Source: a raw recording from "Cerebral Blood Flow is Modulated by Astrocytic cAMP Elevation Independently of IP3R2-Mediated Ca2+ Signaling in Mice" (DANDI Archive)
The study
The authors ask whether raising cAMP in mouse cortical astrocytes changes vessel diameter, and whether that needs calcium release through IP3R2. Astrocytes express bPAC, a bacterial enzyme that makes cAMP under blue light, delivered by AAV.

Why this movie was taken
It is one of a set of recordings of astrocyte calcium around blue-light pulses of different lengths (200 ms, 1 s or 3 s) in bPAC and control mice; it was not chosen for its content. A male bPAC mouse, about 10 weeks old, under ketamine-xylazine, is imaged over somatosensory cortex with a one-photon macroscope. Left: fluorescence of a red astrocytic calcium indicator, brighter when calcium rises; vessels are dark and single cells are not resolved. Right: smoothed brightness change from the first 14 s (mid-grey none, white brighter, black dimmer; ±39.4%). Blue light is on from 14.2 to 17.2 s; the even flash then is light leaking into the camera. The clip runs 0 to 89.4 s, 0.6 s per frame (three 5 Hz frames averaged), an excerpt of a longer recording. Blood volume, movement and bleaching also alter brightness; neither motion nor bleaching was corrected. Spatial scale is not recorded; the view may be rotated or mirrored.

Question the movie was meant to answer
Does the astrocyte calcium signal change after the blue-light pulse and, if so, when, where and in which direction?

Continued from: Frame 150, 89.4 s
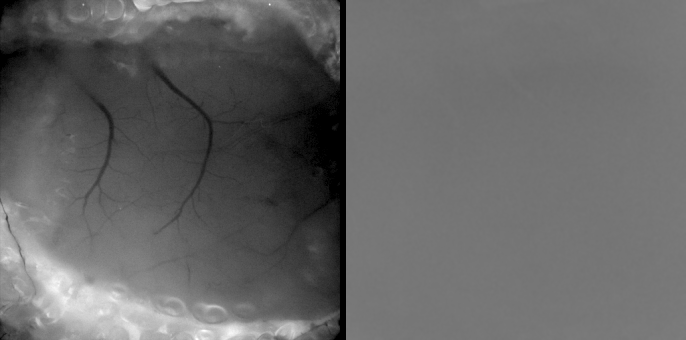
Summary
Astrocytes tile the cortex and wrap its vessels. Here blue light makes their bPAC produce cAMP, which might promote calcium release from internal stores, while pumps restore the resting level. The astrocytes were quiet until the pulse began at 14.2 s. Brightness first jumped everywhere through light leak, then climbed steeply across cortex from about 15.6 s, reaching the map's +39.4% ceiling over much of central cortex by 16.2 s. After light off the signal held a plateau at 17.4-18.6 s, about 40% above baseline around the smaller trunk and 28% beyond the larger one. It then fell nearly together across the field, to about 15% at 23.4 s, 7% at 29.4 s and 4% at 40.8 s. Between 21 and 25 s about a fifth of the remaining excess was cleared every 1.2 s, as expected if pumps outpaced release in each cell. No travelling front or second response appeared. The signal passed below baseline between about 58 and 69 s, depending on the region, ending 3-5% low; bleaching at the pre-pulse rate would explain roughly half. Neither trunk's calibre changed by more than about 1-2%.

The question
Yes: the astrocyte calcium signal rises across most of the visible cortex, most strongly around the smaller trunk and the tissue beyond it. The rise is recognisable about a second into the pulse (15.6-16.2 s), is highest close to or just after light off (17.4-18.6 s), and decays mostly by 29.4 s. The small late decrease is not convincing evidence of a calcium undershoot. Leak still hides the exact onset. In the same set, a control mouse given 1 s of light showed the flash and no transient, while bPAC mice given 200 ms or 1 s rose mainly after the light had ended, so direct light activation of the indicator is unlikely. One control with a shorter pulse is thin evidence, though, and neither cAMP dependence nor IP3R2 is tested.

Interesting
1. The steep rise lags light-on by about a second, and other bPAC recordings given 200 ms, 1 s or 3 s also rise about a second after light-on and peak near 17-18.5 s. The pulse may therefore trigger release that runs its own course, perhaps once cAMP passes a threshold, rather than calcium following the light. I am fairly confident of the timing, less of its cause. Weaker pulses with a cAMP sensor would test for a threshold.

2. Cortex held its plateau for more than a second after light off, then fell together, with the centre reaching half its peak a second or so before the edges. In neurons, bPAC-evoked cAMP currents took about 10 s to halve [PMC8522238], so release may stop downstream of cAMP. Confidence is high for the plateau, low for the mechanism. A cAMP sensor, SERCA inhibition and hemodynamic correction would help.

3. One pulse gave one visible population-wide transient, with no repeat for 72 s after light off. The same mouse given only 1 s of light in another recording responded more strongly, by about 60% against 36% here, so a longer pulse did not buy a larger response. cAMP may fall too soon, or stores or IP3 receptors may become refractory, and different recording conditions could also differ. Confidence is high for the single transient, low for its cause. Paired pulses at different intervals, with cAMP and store-calcium sensors, could separate these.

